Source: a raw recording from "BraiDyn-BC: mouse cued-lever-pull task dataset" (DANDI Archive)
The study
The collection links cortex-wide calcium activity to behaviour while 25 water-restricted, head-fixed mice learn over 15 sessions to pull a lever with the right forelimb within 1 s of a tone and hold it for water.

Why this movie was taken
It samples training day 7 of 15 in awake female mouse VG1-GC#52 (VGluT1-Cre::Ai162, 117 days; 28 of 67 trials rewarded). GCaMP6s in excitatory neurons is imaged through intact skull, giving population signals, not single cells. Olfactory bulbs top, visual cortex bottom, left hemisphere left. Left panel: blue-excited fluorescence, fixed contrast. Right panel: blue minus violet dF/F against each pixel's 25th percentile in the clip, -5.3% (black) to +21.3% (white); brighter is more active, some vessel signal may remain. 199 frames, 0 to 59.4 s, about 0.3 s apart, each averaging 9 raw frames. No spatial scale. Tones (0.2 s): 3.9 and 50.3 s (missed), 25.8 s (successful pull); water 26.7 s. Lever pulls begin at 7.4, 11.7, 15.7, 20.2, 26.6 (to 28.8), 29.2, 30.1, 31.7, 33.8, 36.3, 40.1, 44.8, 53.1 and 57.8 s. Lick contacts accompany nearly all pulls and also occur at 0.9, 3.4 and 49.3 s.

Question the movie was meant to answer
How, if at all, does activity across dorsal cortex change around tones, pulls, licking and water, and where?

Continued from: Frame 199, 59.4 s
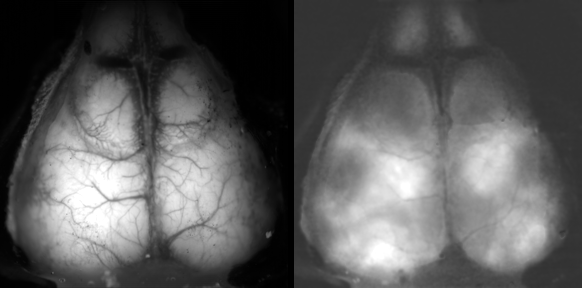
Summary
Excitatory cortical neurons alternated between regional quiet and brief bilateral activation, which GCaMP6s reported with some lag. A lick at 0.9 s, without tone or pull but with strong body movement, coincided with activity across nearly all of dorsal cortex. Of 12 pulls separable from earlier activity, five had a clear bilateral rise in anterolateral motor cortex beforehand (6.6, 11.4, 19.2 to 19.8, 24.0 to 26.4 and 52.2 s) and one a weak rise (56.4 s), usually with parietal or visual areas low. Body movement on the load sensor was only 0.2 to 0.4 of the session mean in the bins around 19, 25 and 57 s, which favours preparation over overt movement. Activity then broadened around movement; frontal cortex usually faded first, while somatosensory and visual areas peaked later (9.3, 21.0, 46.2, 54.0 and 59.1 s). Somatosensory activity followed measured body movement across the clip (correlation about 0.75 in 2 s bins), fitting body feedback and arousal. Around the rewarded hold and following pulls it lasted more than 3 s (27.3 to 30.9 s). The olfactory bulbs often became active after action and outlasted cortex (15.3, 31.5, 51.3 and 54.9 s), probably through sniffing. Brief vessel flares at several movement onsets probably inflated the first steps.

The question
The movie answers this partly. Pulls and licks clearly coincide with widespread bilateral activity, sometimes frontal first, then somatosensory and visual (12.0 and 59.4 s). No clear frontal lead preceded the pulls at 15.7, 31.7, 33.8, 36.3, 40.1 and 44.8 s; retrosplenial cortex led at 40.1 s instead. A day 2 clip of this mouse with no pulls or detected licks also shows strong bilateral frontal activity with parietal lows, so the pattern is not specific to pulling. Left lateral foci hint at right-forelimb feedback, but one also appeared around the 49.3 s lick without a pull. Left posterior cortex rose within 0.6 s of all three tones (4.2, 26.1 and 50.4 s), a possible tone response noticed only afterwards and not seen consistently in the day 2 clip; two tones followed licks and the third met frontal activity already rising (25.5 s). Water at 26.7 s coincided with pulling and licking, so its effect cannot be separated (27.3 s).

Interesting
1. Before several pulls, frontal activity coexists with low, often mirror-image parietal or visual patches (11.4, 52.2 and 57.0 s). I am confident of the parietal lows at 11.4 and 52.2 s, which are present before blood correction, and less sure of the depth of those at 6.6 to 7.2 and 57.0 s, which depend on it. This could be active sensory suppression or simply stillness; mice also move less before self-timed lever pulls in other work (PMC9671502). Body video with recordings from local inhibitory neurons, across many pulls, would test it.

2. The bulbs repeatedly become active late, about 0.6 to 0.9 s behind cortex, and stay active as cortex falls (15.3, 51.3 and 54.9 s), suggesting sniffing after action, perhaps to check for reward. They also rose without listed action at 43.8 s. I am confident of the separation from cortical activity and moderately confident of sniffing, since rapid sniffing alters mitral and tufted firing (PMC6306510). Recording respiration, with water omitted or odours controlled, would test it.

3. Visual activity can be strongly one-sided (left at 14.7 s, right at 20.4 and 52.2 s), yet at 58.8 to 59.4 s the left side caught up later. Eye movements, one-sided visual input or spontaneous activity could explain this. I am confident of the asymmetry but not of its source. Eye tracking, repeated in darkness, would separate them.

